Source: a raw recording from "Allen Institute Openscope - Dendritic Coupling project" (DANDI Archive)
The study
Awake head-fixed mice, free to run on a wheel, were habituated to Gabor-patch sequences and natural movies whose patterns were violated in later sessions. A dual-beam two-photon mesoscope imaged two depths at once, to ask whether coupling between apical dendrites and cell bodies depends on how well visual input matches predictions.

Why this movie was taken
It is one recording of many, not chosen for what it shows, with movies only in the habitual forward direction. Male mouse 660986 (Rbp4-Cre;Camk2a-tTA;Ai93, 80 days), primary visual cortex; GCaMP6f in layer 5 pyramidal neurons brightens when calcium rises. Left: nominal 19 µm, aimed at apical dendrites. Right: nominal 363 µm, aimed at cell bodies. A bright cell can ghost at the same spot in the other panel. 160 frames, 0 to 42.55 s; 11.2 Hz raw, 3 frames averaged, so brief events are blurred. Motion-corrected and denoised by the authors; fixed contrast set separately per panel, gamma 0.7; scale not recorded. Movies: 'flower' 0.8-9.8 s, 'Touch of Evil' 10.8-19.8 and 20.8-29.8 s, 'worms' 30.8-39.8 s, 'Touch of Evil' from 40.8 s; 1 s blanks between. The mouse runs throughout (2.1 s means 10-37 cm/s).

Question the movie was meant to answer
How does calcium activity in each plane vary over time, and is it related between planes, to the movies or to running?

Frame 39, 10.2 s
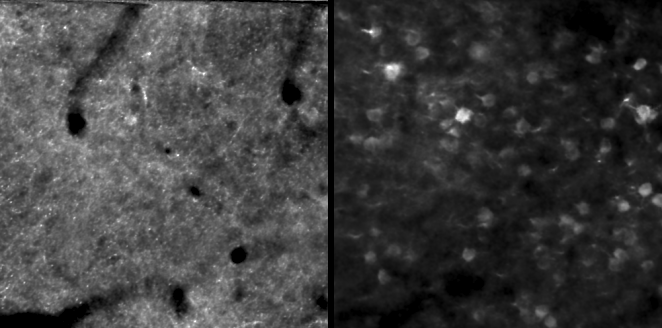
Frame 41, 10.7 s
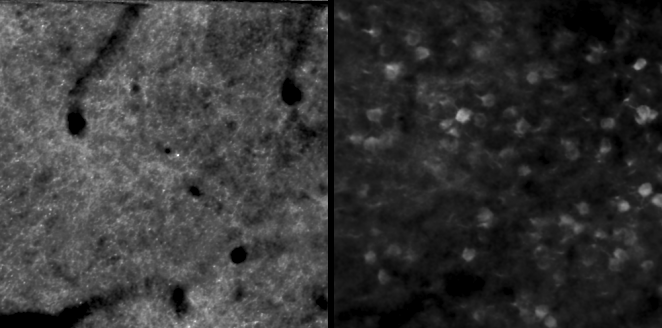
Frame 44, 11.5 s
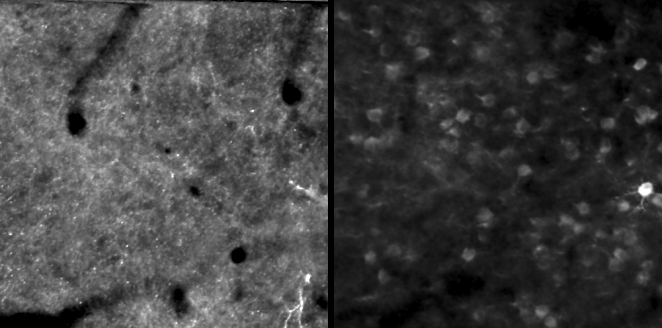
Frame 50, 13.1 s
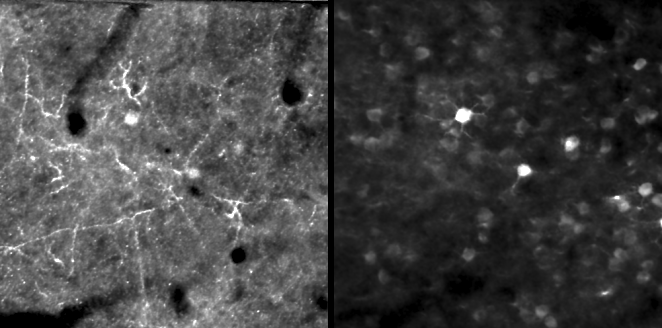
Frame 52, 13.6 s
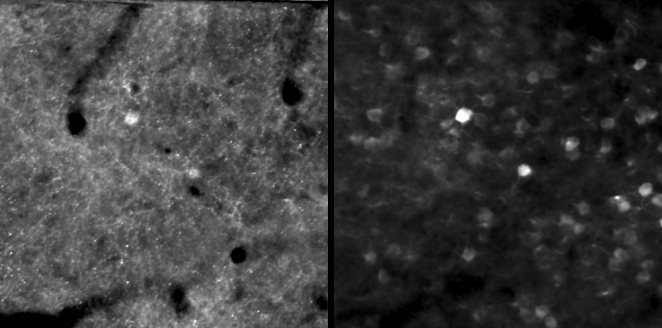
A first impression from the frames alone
Candidate soma-tuft pair whose tuft lights only at the start of each firing bout. Seen: the tuft is lit at 13.1, 22.2-22.5 and 42.5 s, each time as this soma rises. At 10.2 s, when the soma fires in the blank, a short segment beside the same small vessel is also lit, a possible fourth coincidence the notes did not link. The tuft is dark by 13.6 and 22.7 s while the soma stays bright, to 14.4 s and 24.6 s. It is also dark when the soma re-fires at 15.5-15.8 s. Inference: if the tuft belongs to this cell, the first burst reaches it and later sustained firing does not. That would be coupling that changes within a bout, which bears on the study's question. Known from other work: dendritic invasion depends on firing rate and can weaken during prolonged firing. Caution: fast dendritic clearance explains part of the darkening, the 10.2 s segment may be another branch, and no trunk is seen.

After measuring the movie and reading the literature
Dendrite above bright neuron probably belongs to another
A dendrite that seemed to light only when the neuron beneath it started firing also lit once when that neuron was silent, and again 12 days later when it barely changed, so the two are probably not the same cell and no fading link between them is shown.

Which soma owns this tuft cannot be proved from these films: no z-stack or single-cell label exists here. The question is whether the evidence favours the soma almost directly below it, as the first reader proposed when suggesting that its first burst reaches the tuft and later firing does not.

The coincidence is real. In this movie 3 of 4 tuft events (13.1, 22.2-22.5, 42.5 s) come with a rise of that soma, and 0 of 143 time shifts align as well. Motion, repeated frames and the soma's ghost do not explain it.

The pairing then weakens. At 38.5 s the tuft lights, upper and lower parts together, with the soma at baseline. At 10.2 s the soma fires from near rest and the tuft does not rise; the segment lit there is mostly outside the tuft and begins one frame earlier.

One deep structure does better. Of 158 regions, only a small dendrite-like profile at (283,197) rises at 4 of 4 tuft events, and it is far brighter in the deep plane than above. A recording 12 days later is the same field. There the same profile is the best match in the whole deep plane to the tuft pattern (r 0.77, against 0.45 near the soma), and the soma's one large event has no tuft-pattern event.

Several measurements count against me. The profile fires without the tuft in 2 of 6 main-movie events and once later. By plain correlation it ranks third. The later comparison rests on 1 clear tuft event, in which 3 of 5 tuft parts light and the soma region rises slightly (z 2.6-3.8, against 31 in its own event). The right-arm part lights just after the soma's later event; without the tuft pattern, I read it as a passing dendrite.

Darkening during continued firing needs no special mechanism at 13.1 s: the tuft decays like the median of 277 superficial points. Somatic rises with tuft events were also larger (820-1296 ghost units) than those without (164-460). Loss of small somatic events before the tuft, and faster dendritic decay, are published for V1 layer 5 (PMC6974354), so nothing is left as new.

Seen: the events and coincidences. Untested: ownership, and shared drive early in 'Touch of Evil'. Three-frame averaging and denoising hide event order and could hide weak signals. For this one pair, I judge it 85% likely that the soma is not the owner. Closeness and three shared onsets do not identify a soma-tuft pair.

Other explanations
1. Same cell, first burst invades and later firing does not (first reader): about 0.03. For: 3 of 4 tuft events coincide with somatic rises; 0 of 143 time shifts align as well. Against: tuft event at 38.5 s without the soma, none at the 10.2 s burst, none at the later 44.5 s event.
2. Same cell, only large somatic events reach the tuft: about 0.10. For: ghost rises 820-1296 with the tuft (3 of 3) and 164-460 without (3 of 3). Against: the 38.5 s tuft event and the later 26.8 s event with almost no somatic rise; in PMC6974354 1.4% of tuft events lacked a somatic one.
3. Soma at (190,170) owns the tuft: about 0.07. For: r 0.81, onsets at 13 and 42 s. Against: onset z 0 at 22 and 38 s; silent at the later 26.8 s event (z within 0.7).
4. Two overlapping dendrites, one from this soma: about 0.10, overlapping with 2. For: in the later movie only 3 of 5 tuft parts light at 26.8 s. Against: at 38.5 s the upper part lights with the lower (z 7.0 and 6.3).
5. The triangular neighbour: about 0.02. For: it rises at 26.8 and 43.2 s later (r 0.55). Against: r 0.04 in the main movie.
6. Crosstalk or motion: below 0.02; the ghost is a round blob outside the mask, shifts 0.1 px or less.

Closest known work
Nearest: PMC6974354 (Francioni et al. 2019, opened, passages read): mouse V1 layer 5, soma, trunk and tuft imaged in identified single neurons. Tuft events are widespread; about 40% of somatic events, mostly small, are lost before the tuft; 1.4% of tuft events lack a somatic event; decay is slower in soma than dendrites. Same: smaller somatic events without tuft signal, faster dendritic decay. Differs: here the pair is not established. Nothing is left as new.
PMC13050696 (review, opened, passages read): backpropagating spikes shrink along a train, the mechanism the first reader invoked; shown at the dendrite of the same cell, and not needed here.
PMC10860604 (opened, passages read): related OpenScope study without matched compartments.
PMC10192216 (not opened, abstract only): related dataset.

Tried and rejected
Motion, repeated frames and ghosting as causes of the tuft signal: rejected. The 10.2 s segment as a fourth coincidence: rejected, mostly outside the tuft and starting before the soma. Chance alignment: 0 of 143 time shifts as good, so the coincidence is real but does not show ownership. Special darkening: not needed at 13.1 s. The 38.5 s event as only a lower, overlapping dendrite: not supported, the upper part lights too. Triangular neighbour and (190,170) as owners: see rivals. In the later movie the plain mask average caught passing dendrites at 3.5 and 45 s, so I used projection on the tuft pattern. A first registration attempt failed on a software argument and was redone.
DATA HANDLING: averaging 3 raw frames (0.27 s) hides order and brief events, so trunk-first or tuft-first cannot be told. Denoising was by the authors and I could not check whether it removed weak tuft signal at 10.2 or 15.5 s. Display saturation flattens the soma, handled through its ghost. The excerpt ends at the 42.5 s peak. None of these readily creates a forked tuft signal at 38.5 s with a dark soma, but a brief weak somatic event there could be missed.

